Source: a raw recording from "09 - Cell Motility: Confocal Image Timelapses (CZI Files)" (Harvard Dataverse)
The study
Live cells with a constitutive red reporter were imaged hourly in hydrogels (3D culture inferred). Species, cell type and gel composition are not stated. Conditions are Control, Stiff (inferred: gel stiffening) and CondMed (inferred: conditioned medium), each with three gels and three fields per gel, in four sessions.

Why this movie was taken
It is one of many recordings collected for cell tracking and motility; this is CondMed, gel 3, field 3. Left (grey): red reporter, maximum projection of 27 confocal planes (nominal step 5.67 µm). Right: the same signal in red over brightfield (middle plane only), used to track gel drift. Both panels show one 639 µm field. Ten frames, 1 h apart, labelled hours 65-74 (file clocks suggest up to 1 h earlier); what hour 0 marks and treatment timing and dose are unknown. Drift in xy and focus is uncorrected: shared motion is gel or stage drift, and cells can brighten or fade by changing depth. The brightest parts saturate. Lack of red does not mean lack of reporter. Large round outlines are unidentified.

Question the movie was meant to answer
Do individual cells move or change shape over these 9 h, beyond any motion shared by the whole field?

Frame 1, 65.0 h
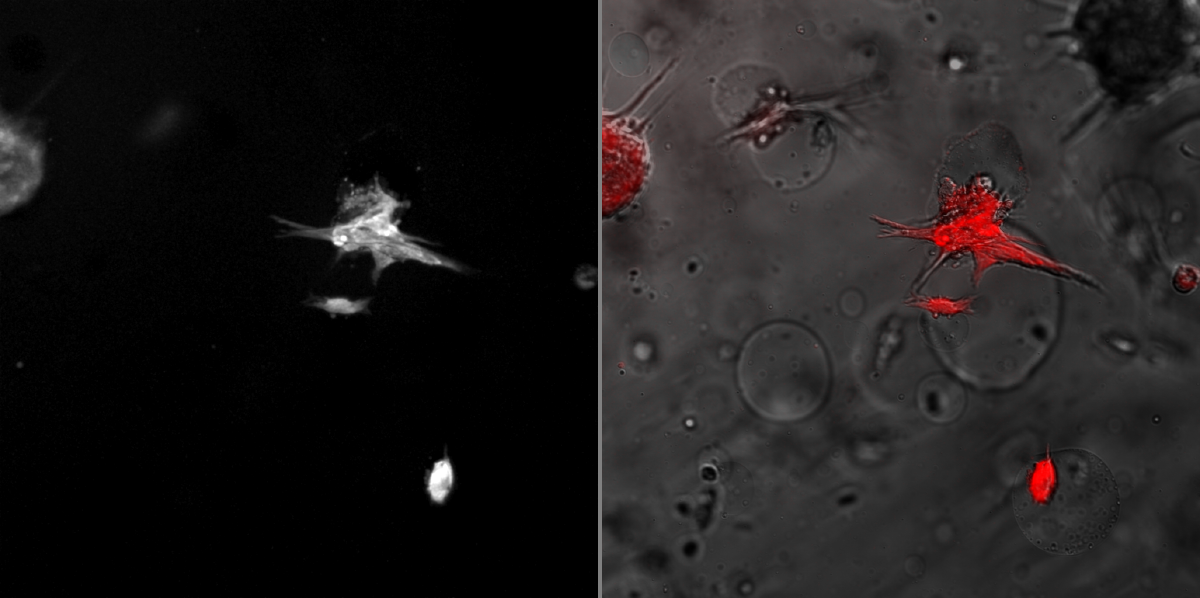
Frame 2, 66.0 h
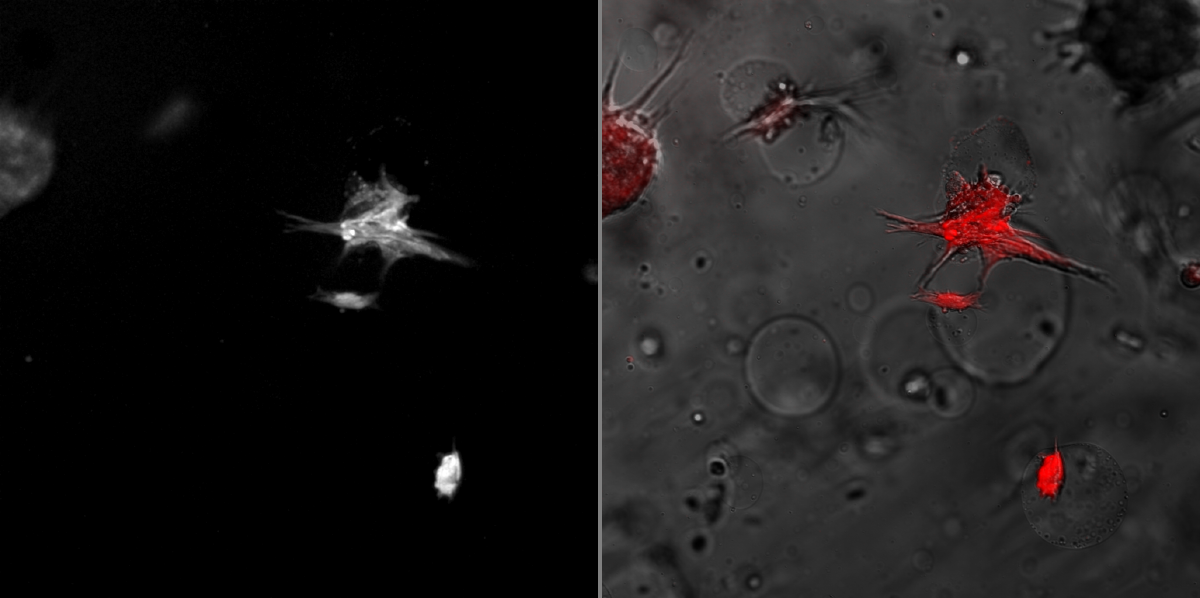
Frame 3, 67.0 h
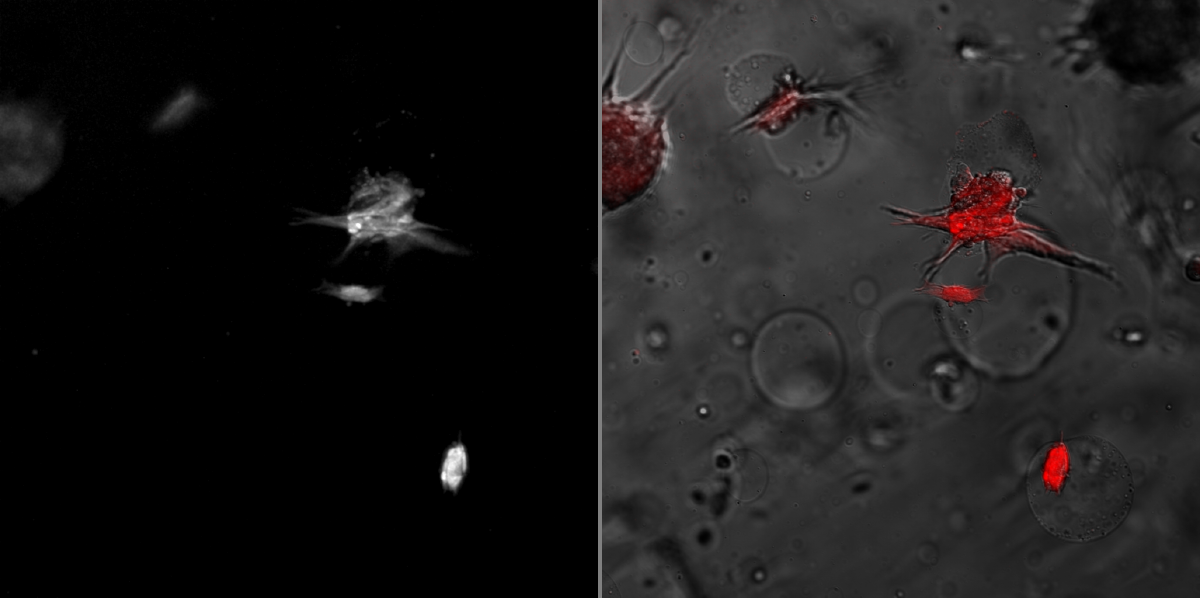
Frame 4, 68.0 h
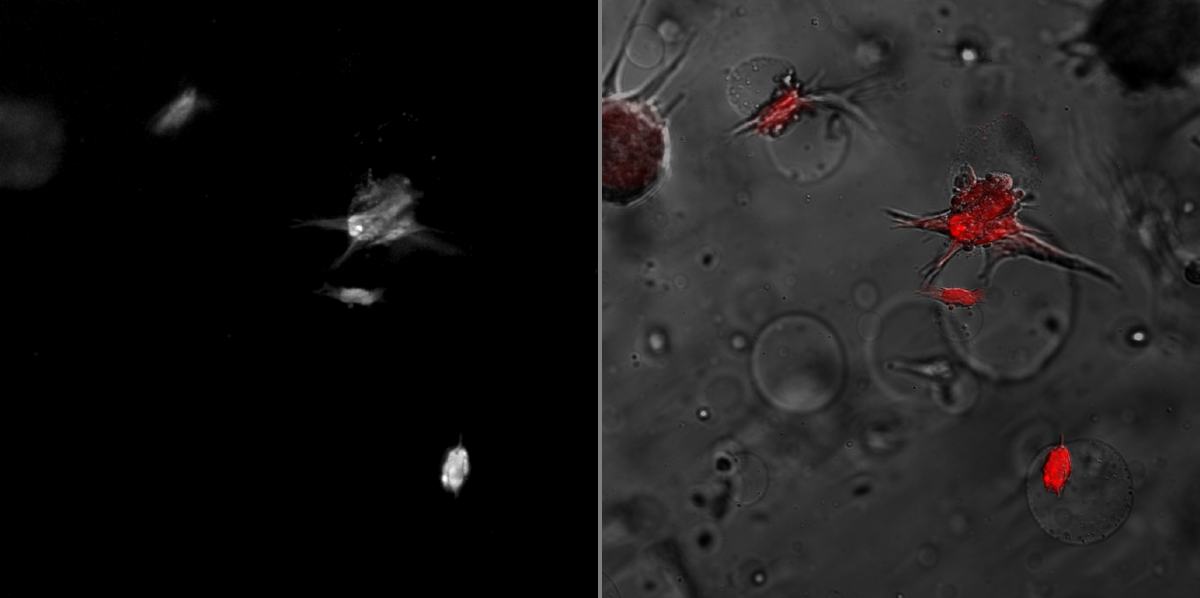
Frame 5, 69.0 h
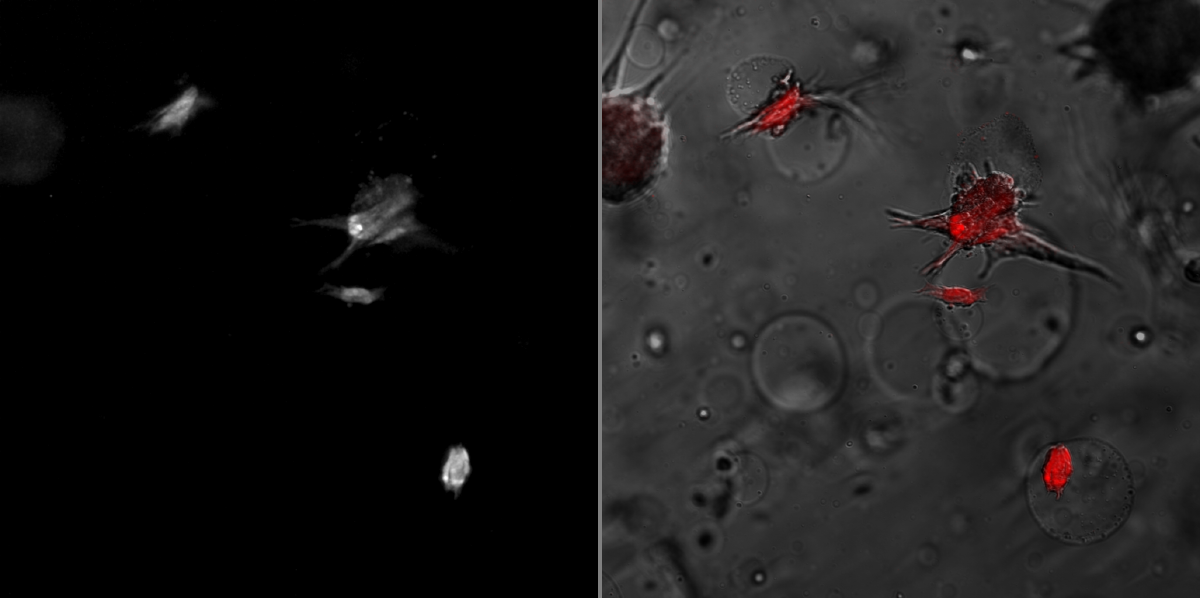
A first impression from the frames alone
A stationary arc of tiny reporter-positive dots beside the central body, not mentioned in the notes. Seen: a broken arc of point-like reporter signals, with a few isolated dots, lies clear of the central body's margin. It is faint at 65 h, obvious from 66 to 72 h, and reduced to a few dots by 74 h. The dots keep roughly the same arrangement, move with the shared drift, and stay discrete while the body's reporter falls. A faint rounded contour seems to lie above the body in later brightfield frames, so the dots may line a round outline. Inference: they could be cell-derived remnants left on a curved surface (retraction-fibre residues, migrasome-like or other vesicles, apoptotic fragments), or the beaded tips of very thin processes still joined to the body. Autofluorescent particles on a bead or bubble are the main mundane alternative. If cell-derived, they would record an earlier position or reach of the central cell.

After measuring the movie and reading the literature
Red specks outline one gel pocket
In one place in one movie, a broken arc of tiny red specks follows the grainy edge of a clear pocket in the gel beside a large cell body; they may be leftovers stuck to the pocket's wall, but neither their depth nor whether they came from the cell was tested.

What this movie cannot test comes first: the depth of the dots, whether their light is reporter or autofluorescence, and whether the cell left them. The raw z-stack, a second channel and cell-free gel are missing. The case is one arc, beside one body.

The central body sits at the lower side of a clear, dome-shaped space with a thin, grainy edge, visible in brightfield from 65 h on. The dots are real, and most follow that edge: 5 of 10, 6 of 9 and 8 of 11 lie within 4 px in frames 4, 6 and 8, against 1.2-1.5 on average for shifted outlines. In frames 1 and 10, when the arc is blurred or mostly gone, the match is not significant, and one of the brightest dots lies 14-15 px inside. Five tracked dots follow the gel to about a pixel. Because the red panel is a projection and brightfield one plane, dots at other depths could overlie the outline; the shape match makes this less likely but does not exclude it.

The first reader's suggestion of a round outline therefore holds in projection. The space looks like a pocket lacking gel: the faint red haze drops at its edge, for example from 5.6-5.9 to 1.0-1.4 on the left in frame 8, and is flat outside. The upper-left cell's pocket is also dark. Against a simple rule, one cell-free outline shows no deficit, a third pocket is too dim to judge, and low haze extends beyond this pocket.

Changing visibility is probably depth drift: one rim dot fades while the inner dot and the upper-left cell brighten. This is inference.

What the dots are stays open. Fragments from the bleb-covered body are the simplest account, about 55%. Autofluorescent debris remains at about 25%: other pockets have beaded walls with almost no red, and none of five other outlines in the field has rim dots above chance. No retreat was seen, so the dots do not show an earlier reach of the cell.

No arc was found in the five other movies opened, at overview gain; one has a similar pocket with two dots. The record does not mention it and no source paper was found. The nearest opened work is on migrasomes and retraction-fibre remnants (PMC11473597); gel degradation around cells is known too (PMC6170409, PMC12683216). What remains is a modest single sighting, useful for its location.

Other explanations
1. Autofluorescent or dye-binding debris, precipitate or polymer on the wall (about 25%). FOR: beaded rims elsewhere without reporter, so granules can be of other origin; no unlabelled channel. AGAINST: only this rim has bright ones, beside a bleb-covered cell; not decisive.
2. Beaded tips of thin processes still joined to the body (about 10%). FOR: a spike and strut protrude into the pocket. AGAINST: no thread visible across the gap at high gain; dots keep their arrangement while the body margin changes. Sub-resolution threads not excluded.
3. The outline is a giant bleb or thin cell edge, not a gel pocket (about 5%). FOR: it joins the body. AGAINST: interior darker than the surrounding haze, outline stable over 9 h.
4. Projection coincidence: dots at other depths overlying a mid-plane outline (up to about 20%, overlaps with the above). FOR: projection; dot G inside; dots fade at different times, so probably lie at different depths. AGAINST: the shape match, though a curved wall would also span depths.
5. Camera/scan artefact or noise: excluded by drift following and persistence.
6. Bleaching or true loss as the cause of fading: unlikely as the main cause, because dot G and the upper-left cell brighten meanwhile; depth drift is inferred, not measured.

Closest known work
Nearest opened: PMC11473597 (migrasome review; passages): migrating cells leave 0.5-3 um vesicles at tips or junctions of retraction fibres, and 50-250 nm 'string of beads' retractosomes. Same: small discrete remnants outside the cell. Different: no retreat or fibres seen here; dots near the resolution limit; reporter localisation unknown.
PMC6170409 (hMSC in HA gels; passages): encapsulated cells secrete matrix or degrade gel around them. Same: cell-modified pericellular space. Different: no dots on a pocket wall in the passages read.
PMC12683216 (protease-cleavable crosslinkers; passages): pericellular versus bulk degradation. Same: a route to a pocket. Different: no residues in the passages read.
PMC9980292 (lung fibroblasts in synthetic gel): found in a check, not opened.
What is left as new: one example of red dots tracing the wall of a gel pocket beside a cell, identity unproven. The search was limited to open titles and abstracts; the last query was refused.

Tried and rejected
Fixed camera/scan artefact (rejected). Chance alignment (rejected in projection for frames 4, 6, 8; not for 1 and 10). Red overlay as the cause of the granular rim (rejected on dot-free rim). Optical halo of the cell as the cause of the dark pocket (disfavoured: haze steps at the rim; but low haze also extends beyond the pocket right and below the body). Bleaching as main cause of fading. Rim dots as a general feature of pockets (came out against: 0 of 5 other outlines). Haze deficit as a mark of every outline (failed for the cell-free one). Per-movie dot counts (abandoned, noise). Averaging or excerpting: each frame was examined singly and all 10 are present; smoothing can blur neighbouring dots into streaks but not create persistent ones (inference).

